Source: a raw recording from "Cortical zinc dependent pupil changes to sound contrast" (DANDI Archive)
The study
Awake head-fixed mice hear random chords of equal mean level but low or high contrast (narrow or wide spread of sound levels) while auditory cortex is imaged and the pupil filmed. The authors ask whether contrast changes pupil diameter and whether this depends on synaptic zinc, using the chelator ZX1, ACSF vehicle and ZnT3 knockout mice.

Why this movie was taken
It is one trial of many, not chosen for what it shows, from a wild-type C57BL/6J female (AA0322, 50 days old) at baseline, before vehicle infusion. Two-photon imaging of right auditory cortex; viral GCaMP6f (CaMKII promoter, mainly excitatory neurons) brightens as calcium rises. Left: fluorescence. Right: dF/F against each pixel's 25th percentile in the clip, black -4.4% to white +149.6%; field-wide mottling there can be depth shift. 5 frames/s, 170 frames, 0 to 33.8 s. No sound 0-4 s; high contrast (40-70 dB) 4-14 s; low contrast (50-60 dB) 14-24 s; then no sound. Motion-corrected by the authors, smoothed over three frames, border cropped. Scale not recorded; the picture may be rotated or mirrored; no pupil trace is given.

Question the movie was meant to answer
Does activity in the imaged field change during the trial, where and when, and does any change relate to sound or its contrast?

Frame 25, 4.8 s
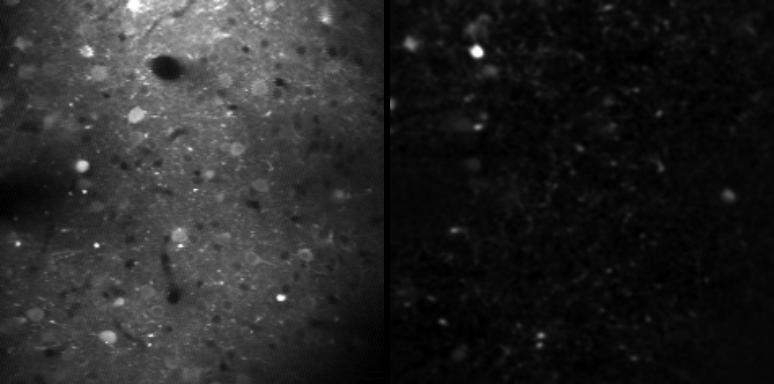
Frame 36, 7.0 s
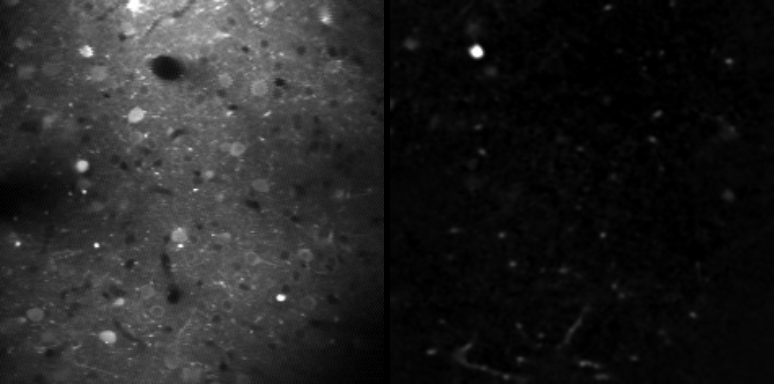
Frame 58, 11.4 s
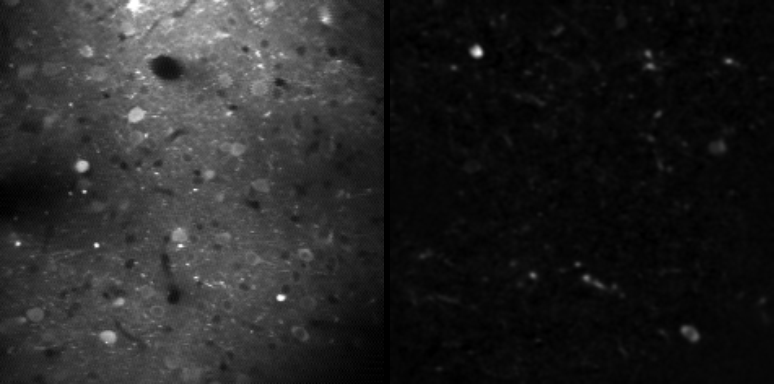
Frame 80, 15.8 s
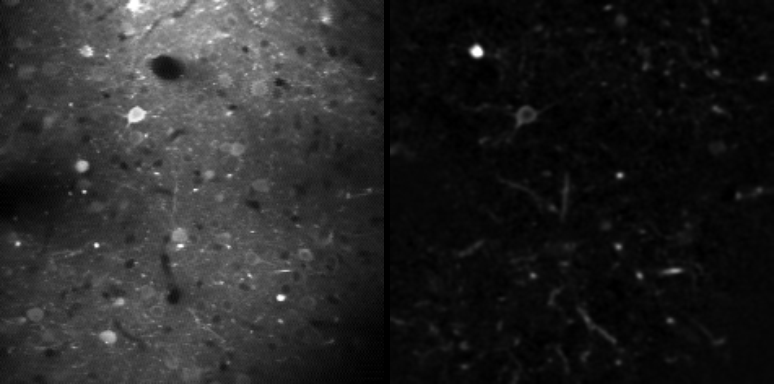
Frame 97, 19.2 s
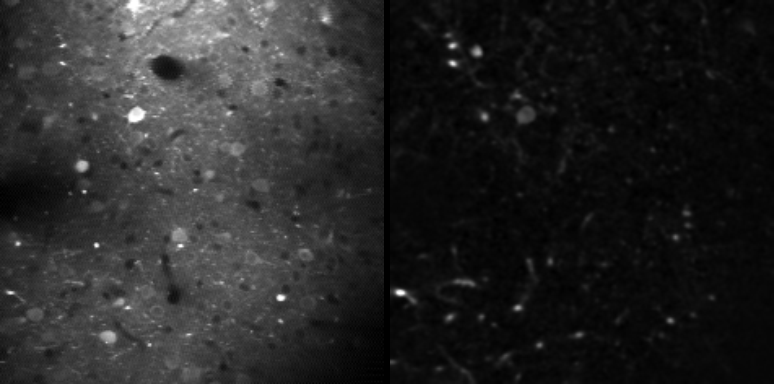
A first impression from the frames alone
One neuron's whole period of raised calcium nearly matches the sound period. Seen: this soma is at baseline at 3.8 s, very bright by 4.8 s and raised in repeated bouts through the chords. It is weaker in late low contrast, still visible at 23.0 s, faint at 24.0 s, almost gone at 24.8 s, and does not reappear in later sampled frames to 33.8 s. The notes judged its individual bouts and found no link to the switch, but the envelope of all its bouts is close to the 4-24 s sound window and is stronger under high contrast. Inference: it may be a sustained, sound-gated cell whose bouts follow particular chords and whose drive falls with contrast or adaptation. Against this, it is one cell in one trial, chosen after viewing, and its strong fall comes about 5 s after the switch.

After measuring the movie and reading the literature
One auditory neuron active through most of a sound
In one trial, a single neuron in a mouse's auditory cortex that was silent before a 20-second sound switched on within one frame of its start, fired in irregular bouts for about 19 seconds and was silent afterwards, but no repeat trial was available to show whether the sound caused this.

What could not be tested comes first. Sound as the cause needs the same cell in repeated trials; only one trial from this animal is supplied. Chord-locking needs the chord sequence, and arousal needs the pupil trace; neither is supplied. So the cause is open.

The observation holds in 1 cell of 1 trial. The soma near the large vessel is dim before the sound, becomes a ring with a dark nucleus in the frame at sound onset, fills, stays raised in bouts and returns to rest. Fitted through the smoothing, onset is 4.00 s. It rises about 210% against a field spread of 2.4%, with image shift of at most 0.1 px. Neither ROI size nor background subtraction changes the pattern. This is real calcium, not display or averaging.

Is it tied to the sound? Its share of inferred drive inside the sound, 0.974, is the highest of 123 active ROIs, and random shifts corrected for picking the best reach it in 4.8% of draws. That is borderline. Persistent onsets just after 4 s are 5 of 59 over six movies (p = 0.033), but four come from one animal; without that movie the count is 1 of 30, this cell itself (p = 0.59). Population steps at 4 s are not unusual in this movie (2 against a mean of 2.6), and other ROIs hold plateaus in silence. Cells in rec_16124288 that looked supportive rise before the sound. I put sound-triggered onset at about 65% and a sound-driven envelope at about 40%.

The match to sound offset is weaker than it looks. The last strong drive is at 22.6 s; the signal at 24 s is decay of that bout.

Contrast dependence is not supported. The mean is 935 in high and 553 in low contrast, but the first 4.4 s of low contrast (866) equal late high contrast (832), and the cell dips and recovers within high contrast. In 1 of 5 other movies, with reverse order, a look-alike is strong in low contrast and weak in high, with 515 before and 498 after its switch. That hints at time since onset, but clipping and tissue movement there make it a lead only.

Nearest known work is PMC2214813: mostly silent cortex with a few sustained responders, to 100 ms tones. Only the 19 s duration is left as new, in one cell. The source paper could not be read; its record shows no such trace. Repeated trials of this cell in both orders would decide.

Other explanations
1. Coincidental spontaneous bout train, about 35%. For: the chance figures above; plateaus running to the end of the movie from 15.8 s (114,134) and from 26.8 s (114,225); 4 of 13 ROIs of large range have a drive share of 0.87 or more. Against: onset within one frame of sound, quiet on both sides.
2. Arousal or movement triggered by the sound, about 20%, overlapping the sound-triggered 65%; untested, no pupil trace. For: another soma (44,20) rises at 3.96 s and again near 20 s. Against: field mean falls after onset.
3. Contrast drives the level, about 10%. For: 935 in high versus 553 in low. Against: the first 4.4 s of low contrast (866) match late high contrast (832). In the reverse-order look-alike the signal is 866 in low contrast, first, and 273 in high contrast, second; 515 in the last 2 s before and 498 in the first 2 s after its switch. That is one cell, up to 91% of its pixels clipped at 5-10 s, in moving tissue; clipping understates its low-contrast level, but focus drift could produce its decline.
4. Gating at sound offset: not supported; last strong drive is 1.4 s early.
5. Motion, focus, bleaching, saturation or display: below 3%.

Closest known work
Nearest: PMC2214813 (opened, passages): awake rat auditory cortex, most cells near-silent, a few with vigorous sustained firing. Same kind of response; its examples are 100 ms tones with spikes recorded, mine is one 20 s chord stream with calcium. What is left as new is only the duration in one cell and one trial.
PMC10412650 (opened, passages): mouse cortex, gain changes after chord-contrast switches with medians 0.29 (to low) and 0.048 (to high), higher gain in low contrast; a fall starting about 4 s after the switch differs from that. PMC6230796 (opened, passages): anaesthetised mouse, contrast gain with chords, multiunit; drops the first second to let neurons adapt. PMC4978722 (opened, passages): anaesthetised rat, activity during 30 s tones decoded from power and phase. PMC4751617 (opened, passages): midbrain cells firing through long sounds, but also long after. PMC7459331 (opened, passages): sparse bursts of 100-200 ms to trained sounds. PMC13399537 (opened, passages): mouse two-photon in continuous noise, tone responses in 0.5 s windows.

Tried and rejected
Motion, duplicate frames, saturation, ring coefficient and ROI size as causes: rejected. Population onset at 4 s in this movie: not found, 2 ROIs versus mean 2.6; the same measure finds 17 at the switch in rec_16124287. Pooled steps at 4 s over six movies: 4.5% to 10.3% of times do as well, depending on threshold. Offset gating: rejected. rec_16124288 as a repeat: withdrawn, its cells fit 3.88 s. Its small sound-window ROIs, range mostly about 0.2, were too weak to separate from tissue or neuropil change. The first count, 6 of 59 with p = 0.009, is replaced by 5 of 59 and 1 of 30.

